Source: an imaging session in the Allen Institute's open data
# Noradrenaline axons in motor cortex follow movement more than reward while one neuron earns water

Eleven minutes into this task, the noradrenaline axons in a patch of mouse motor cortex reached their highest sustained activity of the session and held it for 21 seconds. The mouse was evidently moving vigorously. Yet the cortical neurons that usually fired together with those axons stayed nearly quiet. One of them was wired to a water spout, and the mouse failed four trials in a row.

That episode shows both sides of what this session found. Most of the time the axons and the local circuit changed state together: when the axons rose, about a third of the neurons became more active and a comparable group became less so. But the axons seemed to report that the animal was doing something, while the neurons depended on what it was doing. Water, the point of the whole task, added little to the axons' activity.

## The circuit and the task

The locus coeruleus is a small brainstem nucleus that supplies the cortex with noradrenaline. Other work links its activity to arousal, effort and surprise, and shows that it can promote cortical plasticity. It is therefore a candidate for telling motor cortex when a pattern of activity has paid off. A brain-computer interface is a good place to look for such a message, because the experimenter knows exactly which neuron earns the reward.

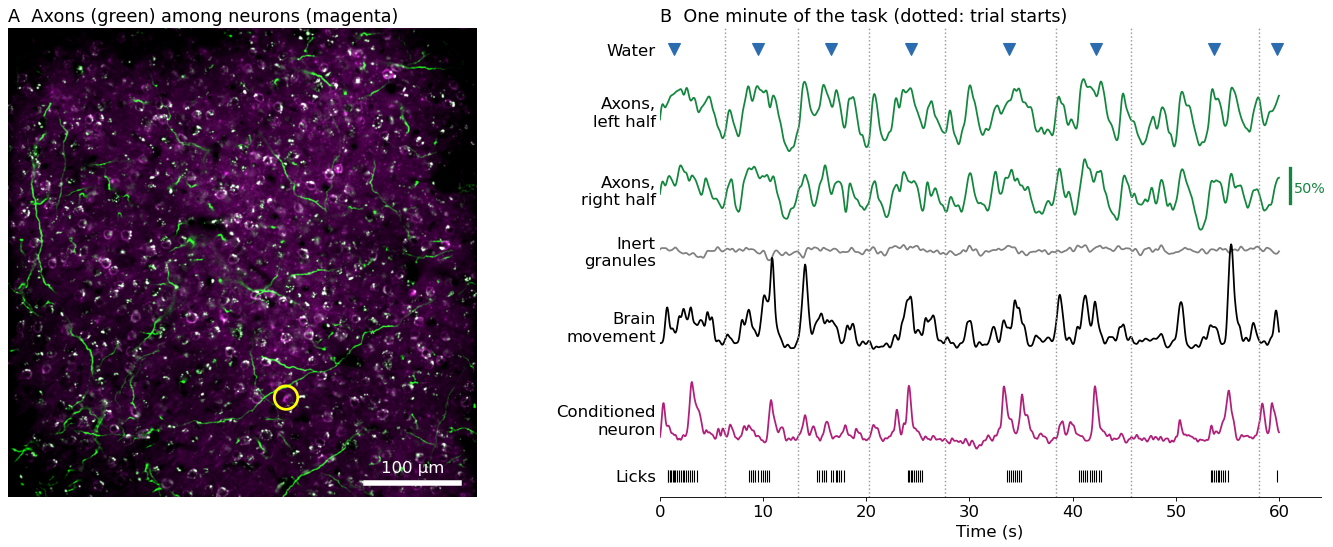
In this six-month-old, water-restricted female mouse, locus coeruleus axons carried a green calcium indicator (jGCaMP8s) and cortical neurons carried a red one (Thy1-jRGECO1a). Both were imaged about 19 times a second in a half-millimetre square of primary motor cortex, 197 µm deep, in layer 2/3. The field held 278 identified neurons, presumably mostly excitatory, crossed by thin axons (panel A). Signals below are given as percent brightness above a quiet baseline, and changes as percentage points. Axonal calcium is a stand-in for firing; noradrenaline release was not measured.

One cell, the conditioned neuron (yellow circle), controlled the spout. Each trial began with the spout withdrawing and a tone. Whenever the neuron's brightness exceeded a threshold, the spout stepped back towards the mouth. If it arrived within ten seconds, a lick released water.

After nearly nine minutes of rest, during which the start cue was given three times, the mouse completed 115 trials in 19 minutes and won 95. It won all of the first 39, in a median of 3.5 seconds. The neuron's leverage on the spout was halved in two steps, at about three and six minutes. At the hardest setting the median trial, counting misses, lasted 7.6 seconds, and ten of the last twenty trials failed. How much earlier training this mouse had is unknown.

## The axons act together and follow movement

The axons were far from silent between rewards. Their pooled signal swung between roughly baseline and 70% above it every few seconds. Axons in the left and right halves of the field rose and fell almost identically (correlation 0.89; panel B above). Some may be branches of the same cell, and pooling hides differences between single axons, but the overall message is much the same across this patch.

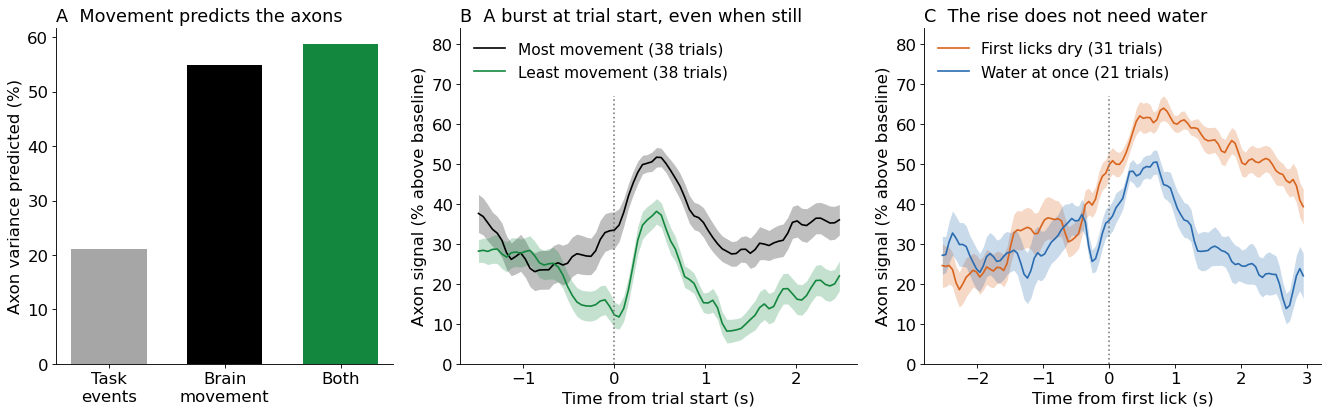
The best predictor of that message was movement, read here from small jolts of the brain that presumably accompany movements of the face and body. Jolts predicted 55% of the axons' variance in held-out stretches of the session. Trial starts, spout steps, licks, water and timeouts together predicted 21%, and everything combined 59% (panel A). The correlation with movement was 0.77 overall and still 0.76 away from licking and trial starts.

A moving brain can fake a signal by carrying thin axons in and out of focus, and it did distort individual stretches of axon. But inert fluorescent granules in the same images showed what pure artefact looks like. As reward approached, about half of them brightened and half dimmed, whereas 92% of 212 axon sites brightened. Pooled together, the granules dimmed by about 5 points during movement, while the axons brightened by about 40.

Noradrenaline axons are known to track whisking, locomotion and pupil size across wide areas of cortex (Collins and colleagues, 2023). In this mouse that general signal remained dominant during a task that formally required no movement until the final lick. The probable source is shared drive to the locus coeruleus from circuits that mobilise the body. Movement and the arousal that accompanies it cannot be separated here.

## The start of a trial excites the axons even when the mouse is still

One axonal response needed no movement large enough to jolt the brain. About 0.15 seconds after the spout began to withdraw, the axons rose. They peaked at 0.3 to 0.5 seconds and were back down by one second. The rise averaged 22 points and appeared on 78% of trials, far beyond anything found at randomly shifted times. It was 19 points on the stillest third of trials and 21 on the most agitated third (panel B above). This looks like the classic brief response of the locus coeruleus to a salient event. The withdrawal and the tone came too close together to divide the credit.

More than a hundred repetitions did not abolish it. The burst reached 39%, 43% and 42% in successive thirds of the session. The rise itself shrank from 26 to 17 points because the level before each trial crept up, a slow change that could partly be optical drift.

The previous outcome predicted what followed the burst. After a rewarded trial, the axons fell back to 17% between one and two seconds into the new trial. After a miss they stayed at 31%, although the peak was similar. The difference survived allowance for movement and time in the session, but it rests on 19 trials. Failure may leave the locus coeruleus more active. Alternatively, the long discharge around a reward may leave it briefly inhibited, since these neurons suppress themselves through their own noradrenaline receptors.

## Water adds little

Averaged around reward, the axons look like a reward signal: they peak just after the water arrives. But most of the climb comes first. They stood at 26% two to three seconds before water, 48% in the last half second, and 54% just afterwards. By three seconds they were back at 24%.

The mouse supplied a useful test by sometimes licking the spout before it had fully arrived. On 31 trials its first licks were dry for at least 0.7 seconds, and on 21 trials the first lick brought water at once. Dry licking was accompanied by at least as much axonal activity as rewarded licking, 58% against 47% (panel C above), though the excess may only reflect dry trials coming later in the session. When water finally came on the dry trials, the axons gained only 2 ± 4 points (mean and standard error). Rewards that took longer to earn drew no larger response once time in the session was allowed for. The 20 timeouts produced no clear change (4 ± 5 points).

The simplest reading is that these axons accompany the act of getting the water. In monkeys, too, the locus coeruleus fires around actions, and more for effortful ones (Varazzani and colleagues, 2015), but effort was not measured here. Mouse noradrenaline axons also signal mismatches between movement and visual feedback (Jordan and Keller, 2023), and these axons might respond to a surprising reward. Here the approaching spout made water highly predictable, and an earned reward was never withheld.

## Some neurons rise with the axons and others fall

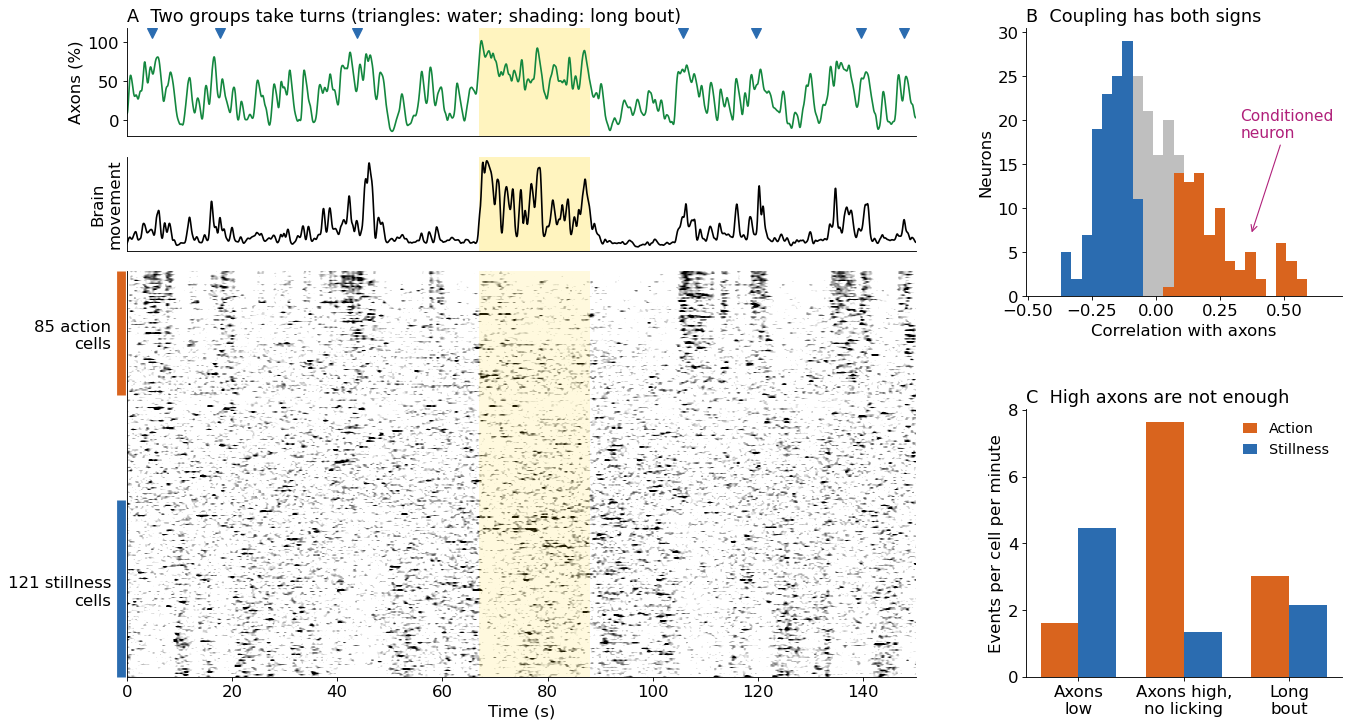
Of the 278 neurons, 85 (31%) were reliably more active when the axons were high, and 121 (44%) were less active. Chance would put one or two in each group, although which group is larger depends on how activity is measured. The same cells rose and fell with movement, so I call them action cells and stillness cells. They are two ends of a continuum, with typical correlations to the axons of 0.19 and −0.16 (panels A and B).

The changes in activity were large and stable. Action cells identified in the first half of the session produced, in the second half, 9.6 calcium events per minute when the axons were in their top third and 1.4 when they were in their bottom third. Stillness cells did the reverse, with 1.2 and 4.7. Over the whole task the action cells prevailed, and the average neuron produced about 5 events per minute with the axons high against 3 with them low. Away from licking the two changes nearly cancelled (3.3 against 3.1), and what changed was mainly which cells were firing.

The division was not confined to drinking: 60 action cells and 94 stillness cells kept their relationship away from all recorded licks, although licks at an out-of-reach spout would go unrecorded. It also survived correction for focus shifts and different treatments of the background glow around each cell. The two kinds were intermingled. A neuron's nearest neighbour gave no hint of its preference (correlation −0.01), and cells close to a visible axon were no more strongly coupled than distant ones.

A similar split is known in layer 5 of motor cortex, where movement excites some output neurons and suppresses others, and blocking noradrenaline receptors abolishes that modulation (Schiemann and colleagues, 2015). Because neighbours here share the axonal signal but respond oppositely, the sign probably comes from each cell's own inputs or receptors. Local inhibition recruited by the action cells is one plausible way of quieting the others.

## High axonal activity is not enough to recruit the action cells

It would be tempting to conclude that the axons flip the cortex between these states. The 21-second bout, shaded in the figure above, argues against a simple switch. The brain shook repeatedly, no lick was recorded, and the axons averaged 63%, about as high as at reward. Action cells nevertheless produced only 3.0 events per minute, against 7.7 during other lick-free periods with high axons (panel C). Stillness cells were also subdued, at 2.2 per minute.

The conditioned neuron did not burst once. The bout lay within a lull of about a minute, so it did not start that silence, but all this axonal activity failed to end it. In six shorter episodes of vigorous movement without licking, the axons were again high and the conditioned neuron was quiet. My guess is that the long bout was grooming or a struggle to change posture; no video was available to check.

Across the session, the axons alone predicted 4.6% of the average neuron's variance. Once movement and task events were known, they added less than one percentage point to the 8.6% already predicted. But movement added just as little once the axons and task events were known, so this cannot say which the neurons follow. Noradrenaline may well amplify the action cells. Even so, they seem to need a further, more specific input, probably one tied to a particular kind of movement, such as licking.

## The conditioned neuron bursts with the axons and pauses for water

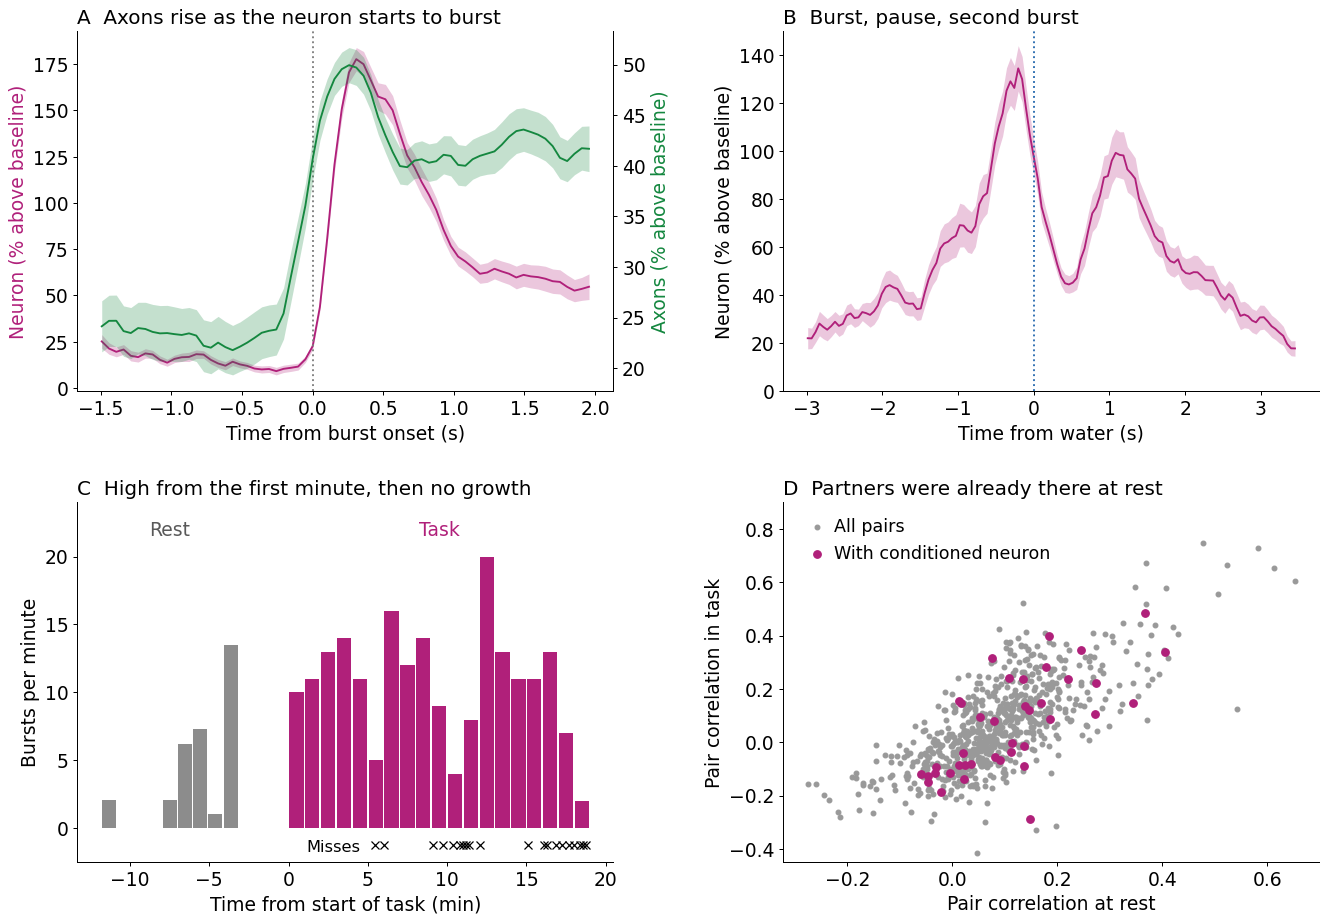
The conditioned neuron was a strong action cell, ranking 17th of 278 in its coupling to the axons. Its bursts, meaning transients more than 80% above baseline, came 21 times a minute when the axons were high and once or twice a minute when they were low. Around 110 isolated bursts, the axons rose by an average of 25 points (panel A), and movement increased in 78% of cases. The neuron probably fires as part of some movement.

The axons began to rise about 0.15 seconds before the neuron did, so the resulting advance of the spout cannot have triggered them. The green indicator is faster than the red one, however, so this lead does not show that the axons drive the cell. The pairing was also loose. Only 20% of 166 axonal surges away from licking and trial starts came with a burst. Isolated bursts after a trial had ended brought no further average rise in the axons.

Around water the neuron followed a sharp sequence (panel B). It burst just before reward, as the task demands. Then it stopped for about half a second, while the axons were at their height and the mouse began to drink. Across 95 rewards, only one or two new sharp rises began in that window, where the usual spacing of its activity predicts about eleven. In an equally long window starting 0.6 seconds after water there were 38. A full second burst followed 53% of rewards, usually while the mouse was still licking, when it could earn nothing.

The cell thus behaves like part of a motor sequence. One guess is that it fires with a mouth or posture adjustment that is suspended during the first licks of water.

## The neuron shows little sign of learning, and early wins required none

In published work with this task, the conditioned neuron typically raises its activity over tens of trials (Daie and colleagues, 2026, a preprint). This one started high. It burst 3.6 times a minute at rest and 10.5 times a minute in the first two minutes of the task. Its rates in successive thirds of the task were 11.1, 10.6 and 10.6 (panel C above). Among 40 cells followed through both periods, it showed the largest gain in mean activity. But it had already reached task levels in the last minute of rest, and it burst as often between trials (12 times a minute) as during them (11).

The early wins say little about skill, because the threshold lay within the flicker of the cell's resting signal. In a simulation of the spout that reproduces 113 of the 115 real outcomes, the rest recording wins almost every trial at the first setting, in a median of five to six seconds. The extra bursts mainly bought speed.

Halving the neuron's leverage did not make it burst more often. Its activity in the final second before the spout arrived did grow, from 76% to 106% between the first and last thirds of rewarded trials. But a harder setting needs larger bursts to finish a trial, and its mean activity across whole trials showed no trend. A larger axonal response at one reward did not predict a faster next trial or a more active neuron.

Misses were mostly silences: 16 of the 20 contained no burst. Silence became costly as the leverage fell and the cell's resting brightness faded by 19% against a fixed threshold. In the simulation, undoing both changes rescues 16 to 19 of the misses. The failures therefore largely reflect a harder task, although waning thirst may explain why bursts became scarce in the last two minutes.

## The same partnerships exist at rest

Among those 40 cells, pairs that fired together at rest also did so in the task (correlation 0.72 across 780 pairs, against at most 0.21 with identities shuffled; panel D above). Distance between cells and shared sensitivity to focus explained almost none of this. The conditioned neuron largely kept its own partners (0.69).

The axons could not be measured at rest, but the division they mark was already there, perhaps because the resting mouse made similar movements. The strongest contrast among the cells' resting fluctuations predicted how each would later couple to the axons (correlation 0.90). One feature did differ. Action and stillness cells were uncorrelated as groups at rest, but opposed in the task (about −0.3, and half that away from licking). The task probably drives existing groups into alternation by imposing a cycle of waiting, acting and drinking.

Taken together, this one session suggests that water was earned by a pattern the cortex already had, with noradrenaline axons active whenever the mouse moved. Their signal arrived at a potentially useful moment for plasticity, overlapping the bursts that moved the spout. But it also accompanied dry licks and fruitless movement. If noradrenaline helps this circuit learn, my guess is that it marks the times when the animal is acting, and that some other signal says which actions worked.

